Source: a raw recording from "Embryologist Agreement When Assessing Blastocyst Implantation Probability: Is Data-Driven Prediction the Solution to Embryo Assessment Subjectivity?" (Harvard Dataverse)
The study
143 time-lapse recordings, each of one human IVF embryo in a microwell. The deposit's spreadsheets show that embryologists and a model graded the videos for implantation probability, and three embryologists gave morphology scores. There are no treatment or control groups.

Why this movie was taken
It is one of the collection used for grading, not chosen for a particular event; its grade and outcome are not given. One living embryo is seen in label-free transmitted light (grey) at one focal plane; the large ring is the well wall. The incubator is EmbryoScope-type (inferred). There are 475 frames about 15 min apart, from 0.7 to 119.1 h on the instrument's clock; frame 100 = 25.4 h, 200 = 50.4 h, 300 = 75.3 h, 400 = 100.4 h. Clock zero is inferred to be insemination. No treatment is recorded; insemination method, culture conditions and pixel size are unknown. Source frames were resampled, so an occasional frame repeats; the later part with no embryo in view was cut. Compressed video, shrunk, corner labels blanked, one fixed contrast, no registration. Abrupt whole-field changes of position, focus or brightness are probably from the instrument or dish handling.

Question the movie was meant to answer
How does this embryo's appearance change over the recording, and when, as a basis for judging its implantation probability?

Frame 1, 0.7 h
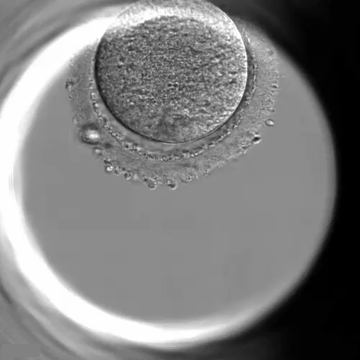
The subject is a single human egg, just inseminated if clock zero is right, still one cell and enclosed in its zona pellucida, the glycoprotein coat that admits sperm and later holds the blastomeres together. The ooplasm fills a smooth, round oolemma and is evenly granular, with mitochondria, vesicles and other organelles scattering the light. No pronuclei are visible, as expected before sperm and egg chromatin have decondensed and been enclosed in new envelopes. I cannot identify a polar body in this focal plane, so neither meiotic stage nor fertilization can be judged. A narrow perivitelline space separates egg from zona, with granular material along the zona's inner face; the rounded bodies on its outer face are probably remnants of corona cells left after denudation.

In other human embryos, sperm entry triggers calcium oscillations that complete meiosis II; pronuclei form, meet and break down at roughly a day, and cleavage follows. Early divisions run largely on maternal RNA and protein until the embryonic genome takes over around the four- to eight-cell stage, before compaction and blastocyst formation. The recording will show whether and when this egg passes each step, and how evenly it divides, which is the evidence graders use to estimate implantation probability.

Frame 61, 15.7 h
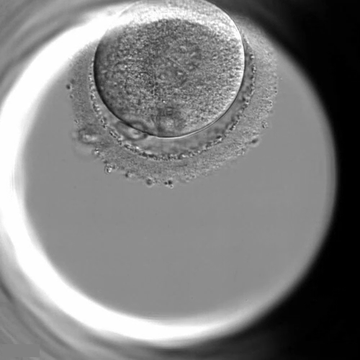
The egg has been activated and is now a zygote that appears to carry two pronuclei. A rounded body arrives in the perivitelline space between 4.2 and 4.4 h and lies against the oolemma by 4.7 h. Its sudden arrival suits a second polar body, expelled as meiosis II finishes, though a first polar body or fragment coming into view is possible; in other human zygotes the second polar body is first seen at about 3 to 3.5 h (PMC7558907). A second rounded structure overlaps the nearby cortex. It sharpens from a smudge already faintly present at 0.7 h, so it may be the first polar body lying out of focus.

Faint, rounded, less granular areas appear in the inner ooplasm from about 10.7 h. By 14.9 to 15.7 h two adjoining outlines can be separated, each holding several small round bodies, probably nucleolar precursors. Nuclear envelopes exclude organelles, which explains the lost granularity. This supports normal two-pronuclear fertilization, although a further pronucleus outside the focal plane cannot be excluded. The oolemma also draws back slightly by 3.2 h while the zona holds its size, widening the perivitelline space, as commonly follows activation. Cleavage has not begun.

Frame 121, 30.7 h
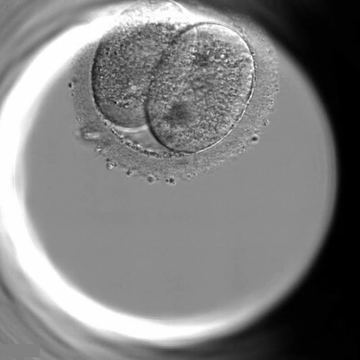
The zygote has completed its first mitosis and is now a two-cell embryo. At 17.9 to 18.2 h two round pronuclei lie side by side, each with several nucleolus-like bodies, which supports two-pronuclear fertilization. Granules had also withdrawn from part of the cortex, leaving a clear halo. The pronuclei are last visible at 19.9 h and gone by 20.2 h, and granules reach that cortex again by 20.7 h, as expected when the envelopes break down for spindle assembly and organelles redistribute. Cytokinesis falls between 22.9 and 23.2 h, about 3 h after the pronuclei fade, close to the 2.5 h average in other human embryos (PMC8458381). If clock zero is insemination, this is slightly ahead of published means of about 24 to 26 h but within their spread (PMC7558907).

The two blastomeres look similar in size, without obvious fragmentation in this plane. They then shift and press against the zona while remaining two cells through 30.7 h. A smoother, rounded area in one at 28.2 h is probably a re-formed interphase nucleus. That cell also keeps a granule-free cortical zone. The dark patch in its sister could be clustered organelles or an out-of-focus polar body.

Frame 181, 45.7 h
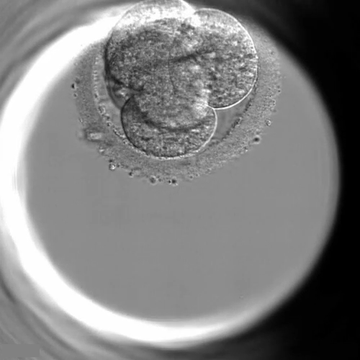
The embryo completes second cleavage early in this interval and appears to open its third at the end. One blastomere furrows at 34.4 h and is two cells by 34.9 h. Its sister notches at 35.4 h, and one of the products shows as a dark crescent behind the lower cell at 35.7 h, so the embryo probably has four cells, although overlap leaves three large profiles dominant until 45.4 h. Both divisions come 11 to 12 h after the first cytokinesis, which allows a full cell cycle and argues against one cell splitting abruptly into three.

A long interphase follows. At 45.4 h the lowest blastomere draws in, and at 45.7 h a curved boundary crosses it, leaving a smaller cell below and another overlapping it. This is most simply the first division of the third round, about 10 h after the second, giving at least five cells; a hidden cell shifting into view is less likely because the change takes a quarter hour. Sharp clefts show that compaction has not begun.

A small rounded body sits in the perivitelline space between blastomeres from 36.7 h, probably a polar body moved by cleavage or a small fragment. The dark patch seen at the two-cell stage stays over the lowest cell and fades by 40.7 h, without settling its identity.

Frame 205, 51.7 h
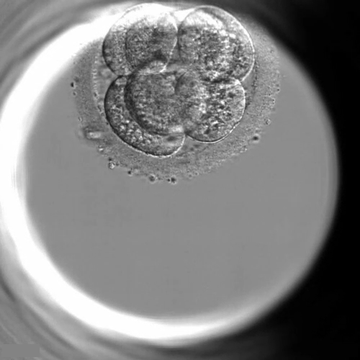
The embryo is in its third round of cleavage, with at least six blastomeres by 51.7 h and probably up to eight, though overlap in one focal plane prevents an exact count. The large cell on one flank constricts at 45.9 h and is two smaller cells separated by a new cleft by 46.2 h, so it divides within about half an hour of the lowest cell. The two large cells above hold back. A new contour crosses one of them at 48.9 to 49.2 h, and the other is replaced by a smaller profile with another contour overlapping it at 49.7 to 50.4 h; these are probably later divisions, although shifting cells could contribute.

These changes begin about 10 h after second cleavage, long enough for a full cycle, and are spread over some 5 h. Such staggered timing is common, as blastomeres no longer share one cell-cycle clock. Cytoplasm is being partitioned without growth, so each cell becomes smaller inside an unchanged zona. Clefts remain sharp, so there is no compaction, and no extensive fragmentation is visible. Activation of the embryonic genome is expected around this stage but cannot be seen here.

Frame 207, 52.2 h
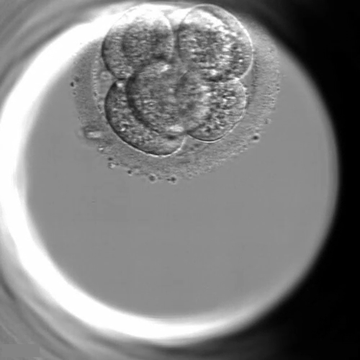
The embryo is holding at the cleavage stage, with no division completed over this half hour: the main blastomere outlines and the sharp clefts between them return almost unchanged at 52.2 h. The different view at 51.9 h comes from a brief focus shift, since the zona and well wall change with it and then recover, so it should not be read as cells moving or dividing.

That other optical level does help the count. A fainter rounded profile extends beyond the upper blastomere nearest the zona's flank, and the overlapping contours around the central cell persist. Blastomeres therefore probably lie stacked in at least two layers, which supports the earlier estimate of six to eight without fixing a number. The cells stay rounded with separate borders, so strong cell-cell adhesion and compaction have not begun. Half an hour is short against a blastomere cell cycle, so this pause does not suggest arrest.

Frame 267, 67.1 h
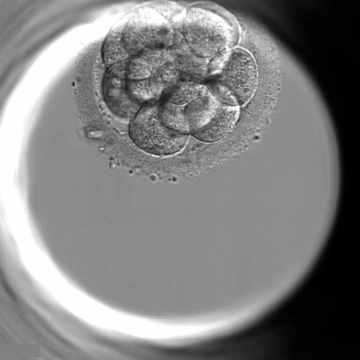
The embryo has passed from a long interphase into a fourth round of cleavage, with several blastomeres dividing close together. For about 12 h, through 64.6 h, the main cells keep their number and arrangement, apart from small shifts. By 67.1 h smaller, rounded profiles and new clefts have replaced the broad lower cells, and a separate cell lies along one flank. I estimate at least ten cells, though overlap prevents an exact count. So many divisions within 2.5 h suggest that several cell cycles stayed loosely aligned, and the pause was not arrest. Continuing beyond eight cells fits embryonic genome activation but does not prove it.

Before dividing, two lower neighbours shared a straighter, broader border by 64.6 h, possibly an early increase in adhesion. Rounded cells and deep clefts at 67.1 h show that compaction is not established; mitotic rounding may have undone any such contact. Small refractile bodies in or over one flank cell could be vacuoles or fragments.

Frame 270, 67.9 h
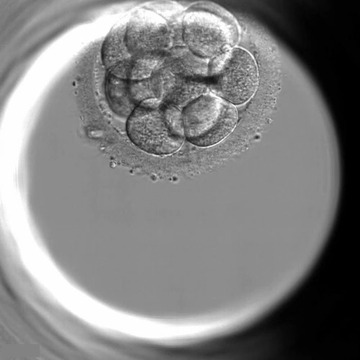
The newly divided blastomeres are settling against one another, and I see no clear new cytokinesis in this interval. Within the first quarter hour the lower central cell loses the crisp inner border it showed at 67.1 h. The lower flank cell then broadens into a fuller rounded profile by 67.9 h, while the small profile wedged between it and its upper neighbour shrinks and disappears from view. Sliding and overlap of neighbours explain this more simply than loss of a cell, so my estimate of at least ten stands. Relaxing cortical tension after mitosis probably lets daughters spread and repack, although a late division hidden in the stack is possible.

Borders between the inner cells also shift, yet the deep clefts persist and the outer cells still bulge separately, so adhesion has not flattened them into a compacted mass. A tiny round body now shows between two upper flank cells, perhaps a fragment or polar body exposed by the movement.

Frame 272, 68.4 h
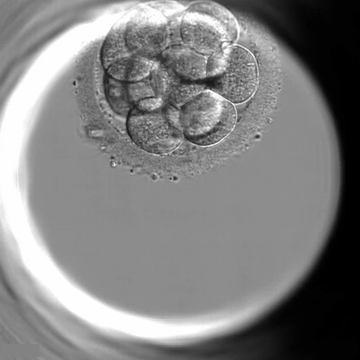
The embryo remains a cluster of separate, stacked blastomeres, and I see no clear new cytokinesis between 67.9 and 68.4 h. The very different arrangement at 68.1 h is another brief focus shift, because zona and well change with it and then recover.

That level helps with the count. A broad, rounded blastomere lies across the upper centre, and another overlaps the lower flank cell, explaining the curved inner edge in that cell at the usual level. Both support at least ten cells in more than one layer. The upper one looks larger than its neighbours, so it may not yet have divided in this round, though two overlapping cells could give the same outline.

Back at the usual level, overlaps beside the left and lower cells are crisper, probably from slight repacking or a small focus difference. Free surfaces still bulge and the deep central cleft persists, so compaction has not begun. The refractile bodies in or over the flank cell also remain, their identity unsettled.

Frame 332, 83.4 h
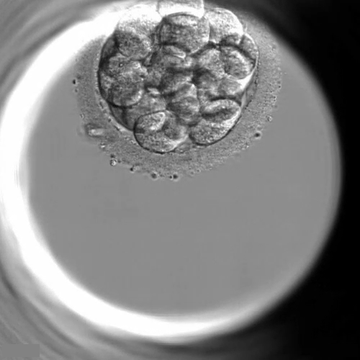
The embryo finishes its fourth round of cleavage late in some cells, rests, and then enters another burst, probably its fifth round. Between 69.1 and 70.1 h the upper and flank cells rearrange sharply. By 71.9 h a row of smaller profiles has replaced the broad upper cells, and by 73 to 74 h one flank cell shows new inner borders. These are probably lagging divisions, though overlap leaves repacking possible. From about 74.5 to 80.4 h the blastomeres mainly slide: the broad flank cell and its lower neighbour stay large and rounded.

An upper cell changes first, at 80.9 h; the flank cell gives way to smaller cells by 81.4 h, and the lower neighbour is subdivided by 82.6 h. By 83.4 h the centre is also more finely divided. I estimate about twenty cells, though stacking prevents a count. The burst starts some 16 h after the fourth round began, long enough for a full cycle, and so many divisions within 2.5 h suggest cycles are still loosely aligned.

At 80.9 h the border between the central and lower cells had softened, perhaps early cadherin-based adhesion, but overlap could blur it too. The distinct, bulging cells at 83.4 h show no established compaction; mitotic rounding may have interrupted it. I see no extensive fragmentation, although the smallest profiles could include fragments.

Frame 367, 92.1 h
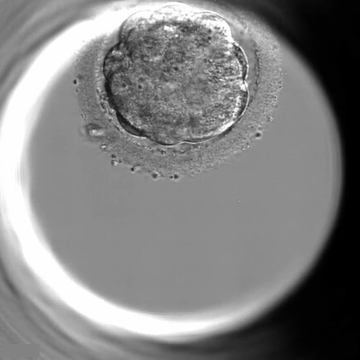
The embryo finishes its burst of cleavage and then compacts into a morula, pulling its blastomeres into one cohesive mass. Broad, rounded profiles on both flanks at 84.6 to 85.1 h give way to several smaller cells between 85.4 and 86.4 h, probably late divisions of cells that had rounded for mitosis, although overlap leaves some repacking possible. Central clefts begin to soften at 87.6 h, largely close by 89.1 h and leave only a few arcs at 90.6 h, so compaction starts within about an hour of the last of these changes. By 92.1 h almost no inner borders remain and the free surfaces are shallow scallops, while the mass has drawn away from the zona, widening the perivitelline space.

The cells have not fused: flattened contacts squeeze out the medium that made clefts refract. In other mammalian embryos, actomyosin tension at the free surfaces drives this flattening, with E-cadherin adhesion holding the contacts; both are probably acting here. The dark crescents at the margin are probably flattened outer cells, though incompletely incorporated cells are possible. No blastocoel is visible yet.

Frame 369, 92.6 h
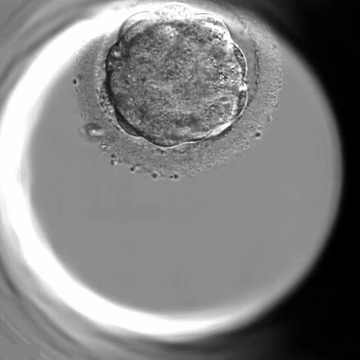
The morula is still tightening, now mainly at its surface. Between 92.1 and 92.6 h the bulging cell on the left flank is drawn in and the notch below it almost disappears, leaving a smoother contour. The scallops along the lower margin also become shallower, and the short cleft running inward from the right flank fades. The view at 92.4 h is another brief focus shift, with zona and well changing too, so only the two ends can be compared.

Flattening of the free surfaces as contacts lengthen fits continued cortical tension and adhesion, and argues against the mass relaxing. Compaction remains uneven: cells next to the well wall still bulge, and a small notch persists on the right flank. Clear crescents around the granular core are probably thin outer cells or organelle-poor cortex. They follow the scalloped margin and do not merge into an enlarging space, so I would not call them a blastocoel.

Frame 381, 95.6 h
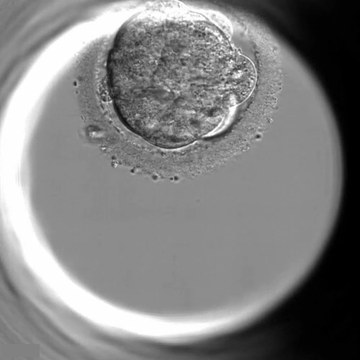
The morula finishes smoothing, then loosens locally on its right flank. From 92.6 to 94.1 h the scallops merge into a nearly continuous outline and granules spread into the clear crescents along that flank, which suggests that those crescents were organelle-poor cortex in surface cells rather than fluid.

The change then reverses quickly. A clear, lens-shaped pocket appears on the lower right flank at 94.6 h, and by 95.1 h a granular cell beside it bulges into the perivitelline space. At 95.6 h the bulge stands out further, another profile protrudes near the well wall, and inner borders reappear, meeting near the centre.

Surface cells are probably rounding for mitosis, roughly 9 to 14 h after the last burst of divisions, which would weaken their flattened contacts. I see no completed cytokinesis, so partial decompaction or exclusion of a cell remains possible. The pocket could be a bleb, a thin cell edge or early trapped fluid; it narrows by 95.6 h rather than expanding, so I would not call it a blastocoel.

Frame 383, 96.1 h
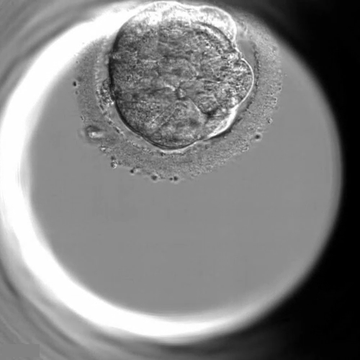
The morula is loosening further, with cell borders reopening deep inside it as well as at the surface. Borders that were faint at 95.6 h are crisp by 96.1 h and radiate from a small refractile spot near the centre, outlining wedge-shaped cells. The profile beside the well wall also swells outward. The right flank cell, in contrast, flattens slightly and broadens its base, so relaxation is not uniform. It may be starting to respread after rounding, but I see no cleavage furrow or clear daughter pair. Mitotic rounding remains a reasonable cause, although involvement of so many borders also fits a wider, temporary drop in contact tension or adhesion.

The view at 95.9 h is a brief focus shift, but it shows a granular, rounded cell where the clear pocket lay. That pocket is therefore more likely the edge of an overlapping cell than trapped fluid. The central spot could be a tiny intercellular space or a cell tip; it is too small to call a blastocoel.

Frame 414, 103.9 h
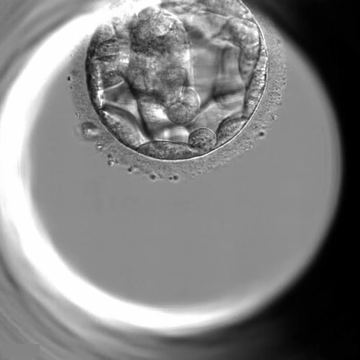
The morula has become an expanding blastocyst, after one more cycle of loosening and tightening. The refractile spot at the meeting of the wedge-shaped cells opens into small clear pockets by 97.4 h, so it was probably an early intercellular space. From 97.6 to 98.4 h many cells stand out as small, rounded profiles with crisp borders, and one bulges outward below; this supports the earlier idea of mitotic rounding, though no furrow is resolved. By 98.9 h most borders and pockets have vanished and the mass is about 5% narrower than at 96.1 h, briefly compact again, while the bulging cell is drawn in by 99.6 h. Renewed cortical tension probably closed the spaces, perhaps expelling some fluid.

Several fluid spaces reopen by 100.1 h. They enlarge and apparently join into a broad blastocoel by 102.6 h, still crossed by cell strands at 103.9 h. In other mammalian embryos, outer cells seal with tight junctions and pump sodium inward, drawing in water whose pressure parts weak contacts. The same process probably closes the perivitelline space and thins the zona here. Outer cells flatten into trophectoderm, while the central clump is a candidate inner cell mass, although overlapping trophectoderm could contribute. The rounded cell inside the lower wall could be dividing or poorly integrated.

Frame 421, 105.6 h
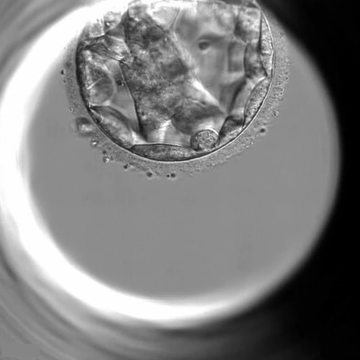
The blastocyst is expanding steadily: its fluid-filled interior widens by nearly a tenth from 103.9 to 105.6 h, while the zona thins visibly as it is pushed outward. Continued ion pumping and water entry through a sealed trophectoderm would explain this, and the absence of any collapse argues that the seal is holding.

The central cells change most. A rounded cell bulges from their lower end through 104.6 h, then flattens into its neighbours by 105.4 h, with no division resolved. The clump broadens and slants, and by 105.6 h it tapers toward the lower right wall. Remaining adhesions are probably being stretched as the walls separate, although the flattening cell may also be spreading actively. The clump spans much of the cavity and may include trophectoderm seen face-on, so it is still only a candidate inner cell mass.

The rounded cell at the lower wall neither flattens nor divides, which makes poor integration somewhat likelier than mitosis. Small dark bodies beside the clump and in the cavity could be cell fragments.

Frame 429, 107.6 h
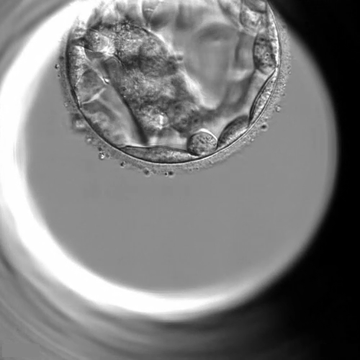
The blastocyst continues to expand without collapse, its interior widening by roughly another 8% while the zona is stretched visibly thinner. The trophectoderm seal and fluid transport therefore still appear effective. Wall cells share in the stretch: those on the lower right flank become thinner lenses, and the floor cell lengthens along the zona.

The candidate inner cell mass withdraws from the upper wall, where its end becomes rounded by 107.4 h, and broadens as its lower end reaches further along the lower right side. This could be loss of adhesions under tension plus repacking, although tilt or trophectoderm crossing the focal plane could contribute. On the left flank, a cell that bulges smoothly through 106.9 h becomes angular by 107.4 h, with thin strands toward the clump and along the wall. Remaining contacts are probably pulling its surface into points; I see no clear division.

The rounded cell at the lower wall still neither spreads nor divides, further favouring poor integration over mitosis.

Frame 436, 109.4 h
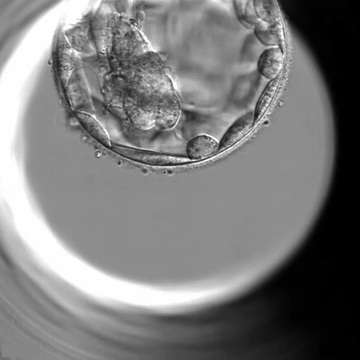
The blastocyst keeps expanding without collapse, widening by nearly another tenth as the zona thins further, while the candidate inner cell mass frees itself from the lower wall and gathers into a tighter clump. Its lower end still tapers toward the floor through 108.6 h, draws up by 109.1 h, and is a rounded, scalloped edge by 109.4 h. Wall separation is probably breaking the remaining adhesions, while cell cohesion and cortical tension round the mass. Its compact form strengthens its identification as inner cell mass, although out-of-focus cells remain beneath it and its full attachment lies out of view.

The strand to the left flank loses its link to the wall cell by about 108.1 h, its refractile bead staying with the clump, and that cell becomes smoothly convex again. This supports tension on a tether as the cause of its angular shape. Its lower neighbour and the floor cell appear as thin trophectoderm lenses.

One right-flank wall cell rounds up from 108.9 h, possibly for mitosis, though no furrow is visible. The rounded cell on the floor remains unchanged.

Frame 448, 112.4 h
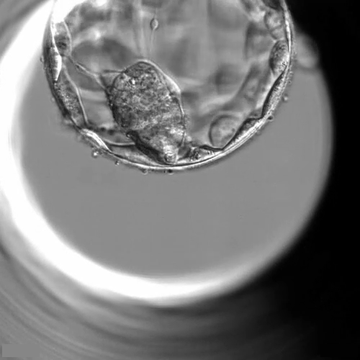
The blastocyst has become fully expanded and may be starting to hatch. Its interior widens only about 5% in 3 h, slower than before, while a rounded, out-of-focus body appears outside the zona on the right flank by 110.9 h and enlarges through 112.4 h. It is probably trophectoderm herniating under cavity pressure through a gap in the thinned zona, although I cannot see the gap.

The inner cell mass, now more convincing, pulls away from the upper wall and its lower end meets the floor by about 110.4 h. Its inner borders then blur and its outline smooths, as expected from strong cohesion and cortical tension. Thin strands still tether it to the left wall, whose cell is drawn into a point until 111.9 h, and to cells above. These resemble the cytoplasmic strings known in other human blastocysts, probably stretched remnants of adhesions.

The rounded right-flank cell flattens without a resolved division. The floor cell loses its ball shape between 109.9 and 110.9 h, perhaps by spreading, which weakens my earlier poor-integration reading; overlap obscures its fate.

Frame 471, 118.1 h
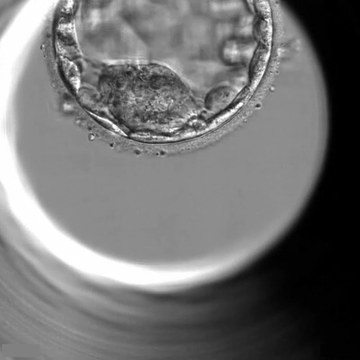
The blastocyst holds its size, or widens slightly, through 116.1 h, then collapses abruptly and begins to refill at once. Within about half an hour, by 116.6 h, the trophectoderm has lost some 28% of its width and pulled off the zona along the right flank, and the zona has recoiled thicker, so its thinning was largely elastic. Even shrinkage in all directions would more than halve the volume. By 118.1 h the trophectoderm is about 22% wider than at its smallest and has closed most of the gap, though it remains about 13% narrower than before. Fluid probably escaped through a brief breach of the seal, and renewed pumping probably explains refilling. Over a third of human blastocysts in pooled studies collapse, with lower rates of euploidy and ongoing pregnancy (PMC10546075).

The inner cell mass loses its visible wall tethers by about 114.9 h and broadens along the floor before the collapse, then becomes a wide dome. Adhesion probably spreads it once tension falls; tilt could contribute.

The outside body blurs from 116.1 h, stays without a visible link as the trophectoderm retracts, and is only irregular material by 118.1 h. That weakens my hatching reading: it may be a stranded bleb or a failed herniation, possibly the leak site.

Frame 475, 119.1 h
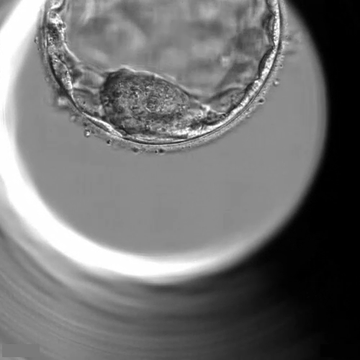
The blastocyst is refilling steadily, which supports a temporary leak that has resealed rather than lasting failure of the trophectoderm. Its width grows by about 9% from 118.1 to 119.1 h without a setback, bringing the trophectoderm back against the zona and thinning that coat again. Continued ion pumping and water entry probably drive this.

Wall cells spread as they are stretched: the rounded cell beside the inner cell mass flattens into a lens by 119.1 h, and the bulging cells on the right flank also lose their rounded profiles, with no division resolved. The inner cell mass changes from a high dome to a lower wedge, its right end tapering along the floor and thin processes reaching the left wall. Wall tension transmitted through adhesions probably reshapes it, though tilt could contribute.

The material outside the right flank does not enlarge as pressure returns, further weakening the hatching reading. The recording ends with a re-expanding blastocyst still inside its zona, with a cohesive inner cell mass; implantation remains unknown.

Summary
This embryo first divides its cytoplasm into smaller cells, then joins them into a tissue that seals and inflates. Two probable pronuclei can be separated by 14.9 to 15.7 h and are gone by 20.2 h; two cells are present by 23.2 h and probably four by 35.7 h. Loosely aligned cleavage bursts follow at about 45.7 to 50.4 h, from 64.9 h with apparent stragglers to about 74 h, and from 80.9 to about 86 h, separated by long interphases, without growth inside an almost unchanged zona. Compaction closes the clefts from 87.6 to 92.1 h, probably through cortical tension and E-cadherin adhesion. The morula loosens from 94.6 to 98.4 h, tightens briefly at 98.9 h, then fluid spaces reopen and apparently join into a blastocoel by 102.6 h. Trophectoderm flattens and stretches the zona, probably by pumping ions that draw in water, while a cohesive inner cell mass gathers. The blastocyst collapses by 116.6 h and is re-expanding, still inside its zona, at 119.1 h.

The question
The movie answers this partly. It shows clearly what changes and when: one cell at 0.7 h, separate blastomeres at 52.2 h, a compacted morula at 92.1 h, an expanding blastocyst at 105.6 h, and a re-expanding one with a distinct inner cell mass at 119.1 h. Steady progression, little visible fragmentation and full expansion would probably favour a good grade. The collapse could count against it, since in other studies collapse goes with lower euploidy and ongoing pregnancy rates (PMC10546075), despite the prompt recovery. Stacked cells prevent exact counts and a firm judgement of symmetry, a further pronucleus out of focus cannot be excluded, and clock zero is inferred. Chromosome content and endometrial state are invisible and no outcome is given, so implantation probability cannot be tested here.

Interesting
1. The morula loosens from 94.6 h, shows many small rounded cells at 97.6 to 98.4 h, and tightens again at 98.9 h before lasting cavitation; its first space appears to open where inner borders meet. Mitotic rounding or a wider drop in contact tension could create weak points for fluid entry. I am confident of the loosening and tightening, unsure of the cause. Imaging chromatin, E-cadherin and myosin in donated embryos would separate these.

2. Strands link the inner cell mass to wall cells until at least 114.1 h, and one wall cell becomes convex again when its strand detaches. They probably carry tension as stretched adhesions, though a signalling role is possible; vesicle-like bodies move along such strings in other human blastocysts (PMC10366360), where strings go with higher live birth rates (PMC9366165). Confidence is moderate; laser-cutting strands while measuring recoil would test it.

3. The collapse takes about half an hour, lets the zona thicken again, and is followed at once by refilling, which adds about 9% to the width in the last hour. Coat thinning therefore looks largely elastic, and the leak temporary. Confidence is high for recoil, low to moderate for a leak near the outside body. Tracer dye and a sodium-pump inhibitor would test leakage and refilling.

